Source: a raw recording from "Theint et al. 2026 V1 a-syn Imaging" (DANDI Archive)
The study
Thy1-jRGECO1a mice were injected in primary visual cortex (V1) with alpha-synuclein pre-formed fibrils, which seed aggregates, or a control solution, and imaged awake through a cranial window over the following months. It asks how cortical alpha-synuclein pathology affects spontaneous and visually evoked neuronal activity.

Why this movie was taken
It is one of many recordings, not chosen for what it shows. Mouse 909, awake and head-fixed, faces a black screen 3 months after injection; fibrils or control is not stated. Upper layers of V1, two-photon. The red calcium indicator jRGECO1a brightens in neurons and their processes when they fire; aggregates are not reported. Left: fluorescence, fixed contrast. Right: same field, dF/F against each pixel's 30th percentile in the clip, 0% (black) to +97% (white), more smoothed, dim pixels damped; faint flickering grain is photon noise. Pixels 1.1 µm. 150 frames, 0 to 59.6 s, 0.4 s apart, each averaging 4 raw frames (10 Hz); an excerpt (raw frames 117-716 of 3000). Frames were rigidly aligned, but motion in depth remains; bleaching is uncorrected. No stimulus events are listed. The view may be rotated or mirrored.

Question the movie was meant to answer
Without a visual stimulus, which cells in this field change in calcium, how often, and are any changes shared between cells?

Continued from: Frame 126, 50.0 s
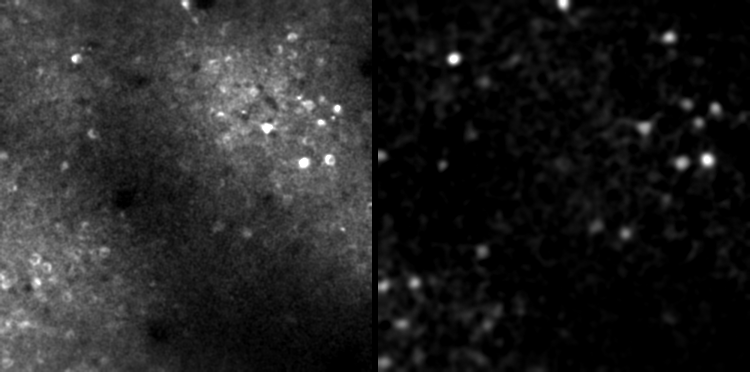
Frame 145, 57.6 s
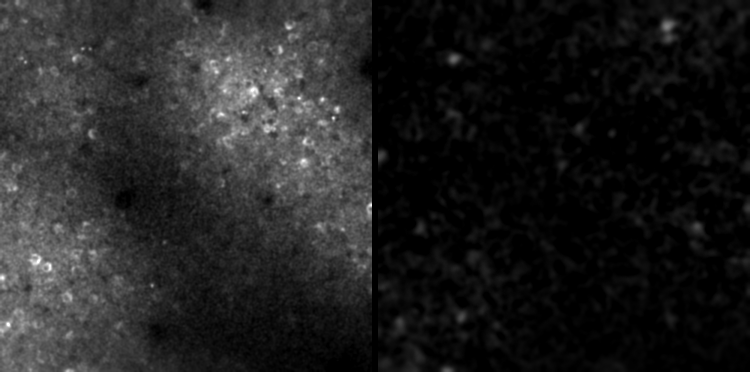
The shared episode ends as a relay rather than a single volley, and the network returns to sparse firing. By 51.2 s the lower-margin repeater is near baseline and its neighbour is weak. The central patch soma, only modestly raised at 50.0 s, is now the strongest cell, and two upper outer somata have brightened again. All this occurs against dark neuropil, so these cells probably kept spiking, which makes the central cell's onset at 50.0 s more secure. The isolated soma across the shadowed band outlasts the neuropil too. By 52.4 s almost all are quiet, so the episode lasted about 3 s. The altered focus of the tissue eases from about 51.6 s, as the last cells fade, so it may have hastened the apparent end of some.

At 53.6 s one soma across the band, which also fired at 47.2 s, fires very strongly and virtually alone. Weak, broad neuropil at 53.6 and 55.2 s recruits few cells and could be weak input or movement. One of the upper outer somata at 55.2 s, the central soma at 56.4 s and another outer soma at 56.8 s each rise again, probably repeats, before near silence at 57.6 s. The lower-margin repeater shows no clear burst after 50.0 s, which argues against a regular rhythm, though brief events could be missed.

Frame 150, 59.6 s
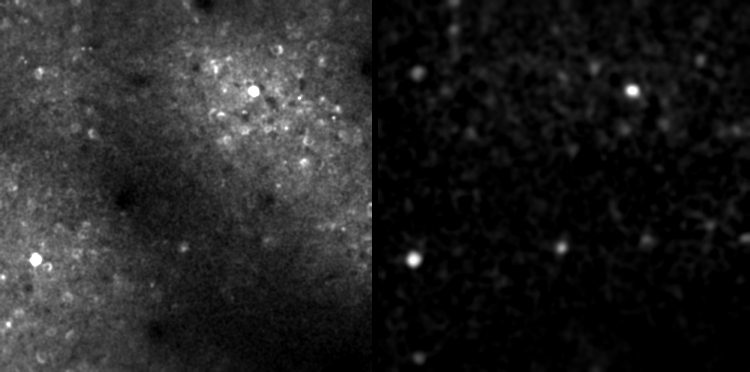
The network ends the clip as it has mostly run, with near silence broken by strong bursts in single neurons. Across the shadowed band, a soma that was already a clear ring rises at 58.4 s, is strongly active by 58.8 s and stays so to 59.6 s, while the ring beside it hardly changes. That makes sustained spiking far likelier than refocusing. A bright patch soma, the upper one of the opening pair, fires strongly from 59.2 s, slightly less by 59.6 s. Their onsets differ by about 0.4 to 0.8 s, so overlap alone does not show shared drive.

The patch's lower-margin repeater rises only modestly at 58.4 to 58.8 s, probably a few spikes. Two somata inside the band emerge at 59.2 s and one persists; both are newly distinct, so a depth shift remains possible. Neuropil goes dark around the patch at 58.8 s and returns faintly.

Over this minute, cells fired mainly independently, with occasional staggered co-activity. The exceptions are the spells at 21.6 to 22.4 s and 49.6 to 51.2 s, which recruited largely the same cells and involved more neurons than chance overlap would give.

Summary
These upper-layer V1 neurons, probably mostly pyramidal cells, admit calcium when they spike, and jRGECO1a brightens until it is cleared. In this line the signal halves within about 0.1 to 0.2 s in V1 of anaesthetised mice (PMC6181368), so signals lasting several frames imply continued spiking. With only a black screen, activity presumably comes from cortical circuits, thalamus and arousal.

The network was mostly sparse: a few somata burst, mostly for about 0.4 to 2 s, then others took over. Two neighbouring patch somata were active together at 0.0 s and near baseline by 0.8 s. A soma on the patch's inner margin fired at 4.0 and 7.6 s, and a different one at its outer lower margin at 13.2, 16.8, 19.6, 32.8 (moderately), 36.4 to 37.2 and 49.6 s. Across the shadowed band, neurons took turns around 27 to 31 s.

Broader activity appeared at 7.2 to 7.6 s, 21.6 to 22.4 s and, most strongly, 49.6 s, when five outer patch somata, cells across the band and neuropil rose together, then faded unevenly by 52.4 s. Firing was sparse again to the end. Neuropil often rose or fell by about 10 percentage points within a frame. Most such falls left the pattern of rings unchanged, so brief shared input is a better explanation for them than movement.

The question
Partly answered. Somata throughout the patch, across the band and a few within the shadow changed. Of about 114 responding cells, three quarters showed one to three rises in the minute. The most active was an outer patch soma, with about ten rises totalling some 15 s, longest at 18.4 to 23.6 s and 48.4 to 51.6 s. The outer lower-margin soma had about six clear bursts in irregular clusters, with weaker rises between.

Most firing was unshared, but two spells were. Up to 13 cells were active at once at 21.6 to 22.4 s and 16 at 50.0 s, where independent timing would rarely give more than 11, and 14 of the 17 cells in the first spell returned in the second. Onsets were staggered. In both spells the tissue also took on a similar altered focus, so movement probably accompanied them and some weak cells may only have come into view. Co-activity at 7.6, 30 to 31, 35.2 and 40.0 s is weaker evidence. Two other mice, and this mouse at 5 months, show similarly sparse firing with occasional co-active moments.

Exact rates are not secure: 0.4 s averaging blurs events, some cells enter and leave focus, and shadowed cells are dim. A minute without movement or pupil records cannot establish arousal as the cause; in darkness, V1 excitatory cells were largely unresponsive to running (PMC5030095). Nor can it show an effect of fibrils.

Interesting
1. The opening pair separates. The upper soma, active with its neighbour at 0.0 s, fires without it at 2.0, 3.6, 11.2, 19.2 and 59.2 s; at 42.8 s the neighbour is the more raised one. They may share input only occasionally. Fairly sure. Test: correlate both over all 3000 frames against time-shifted controls.

2. Largely the same group of cells rises at 21.6 s and 49.6 s, and three of its members at 31.2 s. It could be a recurring ensemble, as in other V1 work (PMC8376248), or cells recruited whenever the mouse moves. Several members also fire outside these spells, so focus alone is unlikely. Sure of the recurrence, unsure of the cause. Test: imaging several depths with running and pupil records, over the full recording.

3. Small bright puncta, near the field edge and at the patch's outer side, persist through the minute without comparable bursts. They could be sensor held in lysosomes, known for jRGECO1a in other work (PMC4846379, PMC6181368), or autofluorescent lipofuscin. Sure they persist, unsure of identity. Test: emission spectra, unlabelled mice and LAMP1 staining.

